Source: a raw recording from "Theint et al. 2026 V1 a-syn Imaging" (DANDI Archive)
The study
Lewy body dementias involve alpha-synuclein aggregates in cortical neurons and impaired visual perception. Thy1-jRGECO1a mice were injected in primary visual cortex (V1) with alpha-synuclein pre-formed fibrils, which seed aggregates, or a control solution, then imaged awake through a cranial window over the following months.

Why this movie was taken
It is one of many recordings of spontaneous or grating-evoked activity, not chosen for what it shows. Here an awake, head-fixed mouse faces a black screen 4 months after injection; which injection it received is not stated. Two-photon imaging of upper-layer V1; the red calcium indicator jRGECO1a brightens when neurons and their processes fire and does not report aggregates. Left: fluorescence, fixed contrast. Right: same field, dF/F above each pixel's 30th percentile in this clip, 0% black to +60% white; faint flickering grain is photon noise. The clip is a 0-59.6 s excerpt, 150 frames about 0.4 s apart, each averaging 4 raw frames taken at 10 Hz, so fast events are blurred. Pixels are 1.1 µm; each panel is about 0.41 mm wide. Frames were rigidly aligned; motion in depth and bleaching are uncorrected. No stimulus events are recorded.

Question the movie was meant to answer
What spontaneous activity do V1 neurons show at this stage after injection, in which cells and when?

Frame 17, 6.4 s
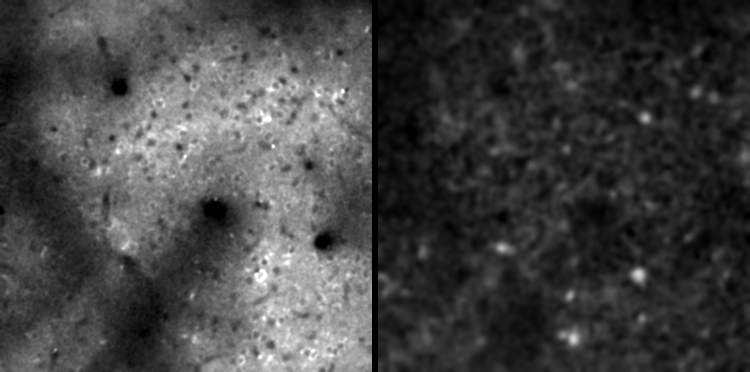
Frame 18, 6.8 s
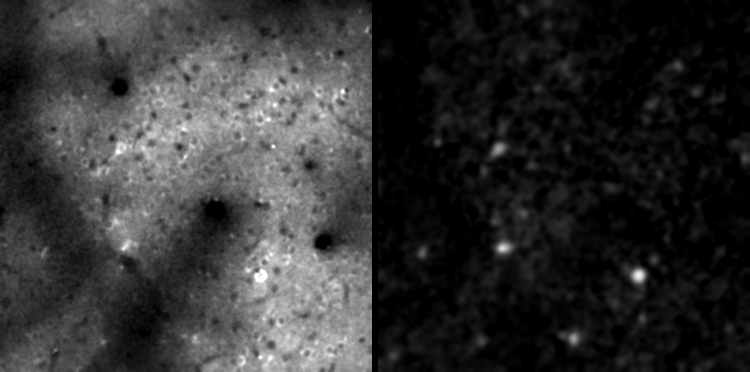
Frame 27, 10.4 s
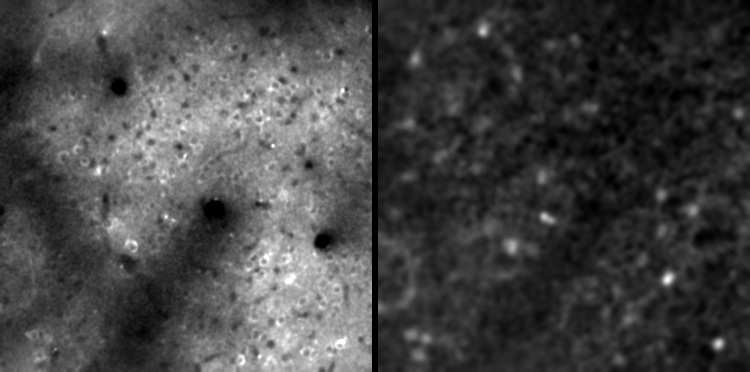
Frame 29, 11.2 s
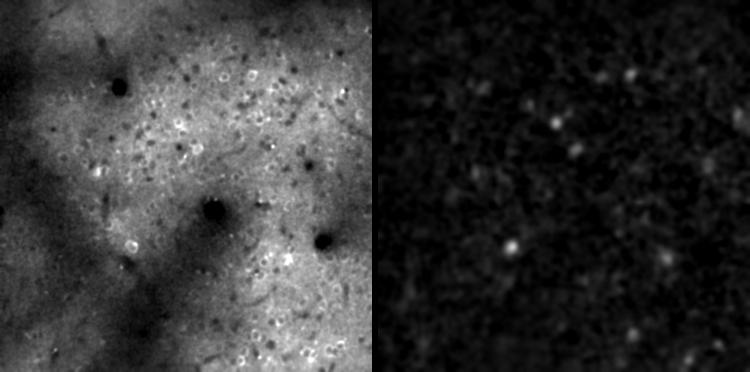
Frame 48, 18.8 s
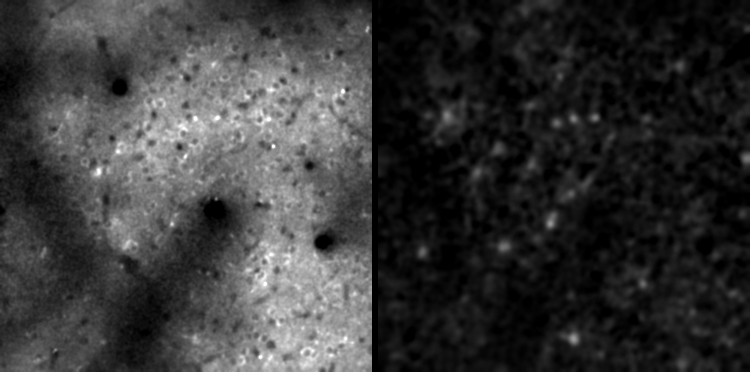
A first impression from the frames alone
One distant cell pair brightens together in three successive epochs, then stops doing so. Seen: both cells are bright at 8.4 s, both are raised at 11.2 s, the upper flares with the lower weakly raised at 11.6 s, and both flare again at 15.2 s. Faint matching spots seem to remain at both positions in the 13.6 s lull. The epochs are roughly 3-3.5 s apart. In later sampled frames only the upper cell seems to return (34.0 s), without its partner. The earlier notes treat these as separate bursts and the summary omits the pair. Inference: a small ensemble may be transiently recruited by a common input and then released. Motion near 7.2-8.8 and 10.0 s could help reveal both cells, but their ring cytoplasm also flares in raw fluorescence at 8.4 and 15.2 s. The pair was picked by eye from many cells, so chance is a serious alternative.

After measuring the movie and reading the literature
Two distant cells flare together, perhaps by chance
Two nerve cells a tenth of a millimetre apart in a mouse's visual cortex really do brighten together in three bursts over about seven seconds and later fire separately, but among thousands of cell pairs in this one-minute clip a match this good often turns up by luck, and groups of cells firing together spontaneously are already well known.

Tests first: after allowing for selection, none supports a special pair. A best distant pair this correlated appears in 15-19% of independent-shift runs, 15% after motion and population regression, and 27-58% of runs when slow shared state is kept by jittering traces only 1.2-4.8 s. Allowing any pair in any 11 s window, 150 of 150 shuffles match it. The full 10 Hz session, behaviour and a depth trace were not available.

The description itself holds: 3 of 3 stated epochs. Two ring-shaped somata 102 µm apart brighten in place with large neuropil-subtracted transients at 8.0-8.4 s (about 40% each), 11.2-11.6 s (A up to 51%, B about 22%) and 14.8-15.2 s (about 41% each); a small joint peak at 12.8 s lies between. B's spot in the 13.6 s lull is marginal. Pairing is imperfect: B fires alone at 9.2 s, A at 34.0 s, and B at 40.4 s, which the reader missed. Correlation is 0.73 within frames 18-45 and 0.03 outside.

The joint epochs are cell activity, not optics: focus is ordinary at those frames and both cells stay dark in the worst-focus frame; r remains 0.66 after regression. A caveat is that both late solo events fall on poor-focus frames (8th and 1st percentile), so the uncoupling is less secure than the coupling.

Processing could not create bright rings, but it could sharpen the coincidence: averaging four 10 Hz frames merges events up to 0.4 s apart and the indicator decay spreads them, so 'together' means within about 0.4 s. The 60 s excerpt, one fifth of the session, makes both the three coincidences and the later separation small-number statements (inference).

In favour of shared drive: the correlation vanishes two frames away, and the field has more correlated pairs than expected (23 against 1.5; 7 against 0.6 after regression; 25 against 2.6-5.3 under jitter). Part of that may be motion, as mean activity tracks the focus index at -0.40. No convincing third member was found. Common input, release and arousal are untested. The pair could not be found in the overlapping clip of the same mouse.

The source paper could not be opened. The nearest paper opened, PMC8376248, already reports spontaneous, partly transient ensembles in awake mouse layer 2/3; 100 µm is unremarkable (PMC5519560). What is left as new, pair coupling for seconds, is one pair in one clip and is not established.

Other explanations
1. Transient common input to a specific small ensemble, about 25%. For: in the window the correlation is sharp at zero lag and gone at ±2 frames, and survives regression. Against: not significant after selection on any test run; no convincing third member: the other strong ROI active in all three epochs, (94,82), does not follow the pair (r -0.13 and -0.03).
2. Depth shift or motion as cause of the joint epochs, under 5%. Against: ordinary focus at those frames; in the worst-focus frame (113) both cells are at 0.01 and 0.04; partial r 0.66. For: weak negative correlation with the focus index (A -0.13, B -0.22 with ROIs masked; -0.27, -0.31 unmasked), and the two late solo events are on poor-focus frames, so the 'release' half is less secure than the joint half.
3. Neuropil or global brightness, under 5%. Against: local neuropil is up only 4-9% while somata rise 36-43% in epoch 1.
4. Arousal, running or whisking bout: a form of shared state, untested because no behaviour is recorded. Mean ROI activity is only slightly higher in the window (0.034 against 0.027).
5. Alpha-synuclein effect: untestable, injection unknown.

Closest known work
Nearest, PMC8376248 (passages opened): two-photon imaging of layer 2/3 visual cortex in awake mice; spontaneous ensembles defined by coactivity beyond circular shifts; about half are transient, seen in one session. Same: area, method, spontaneous coactivity, shift null. Different: many-neuron ensembles over sessions and days, not one pair within a minute; GCaMP mice without fibrils. Left as new: only the seconds-long single-pair coupling and uncoupling, which is not established here.
PMC8643497 (passages opened): fibril-seeded mice, somatosensory layer 2/3; pair correlations raised during whisking, not at rest. Different: area, injection site, no single-pair bout.
PMC5519560 (passages opened): V1 cell-to-cell noise correlations fall about 23% by 200 µm, so 100 µm is not remarkable. Different: visual stimulation.
PMC4338011 (abstract only): spontaneous pair correlations in mouse V1.

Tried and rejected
Focus, lateral motion and global brightness as cause of the joint epochs: rejected. A larger ensemble: no convincing third soma. Naive single-pair shift test (0 of 141 shifts reach it): rejected as evidence because the pair was selected by eye. At least 3 coincident peaks with equal event overlap: 9 pairs observed, 0.96 expected, yet 61% of shuffles contain one. State-preserving jitter and any-window tests: came out against the pair being special. Matching the cells in rec_16236323: failed. A first event listing for the other top pairs used swapped coordinates and was redone. Not possible here: 10 Hz timing, full session, behaviour, a true depth trace.

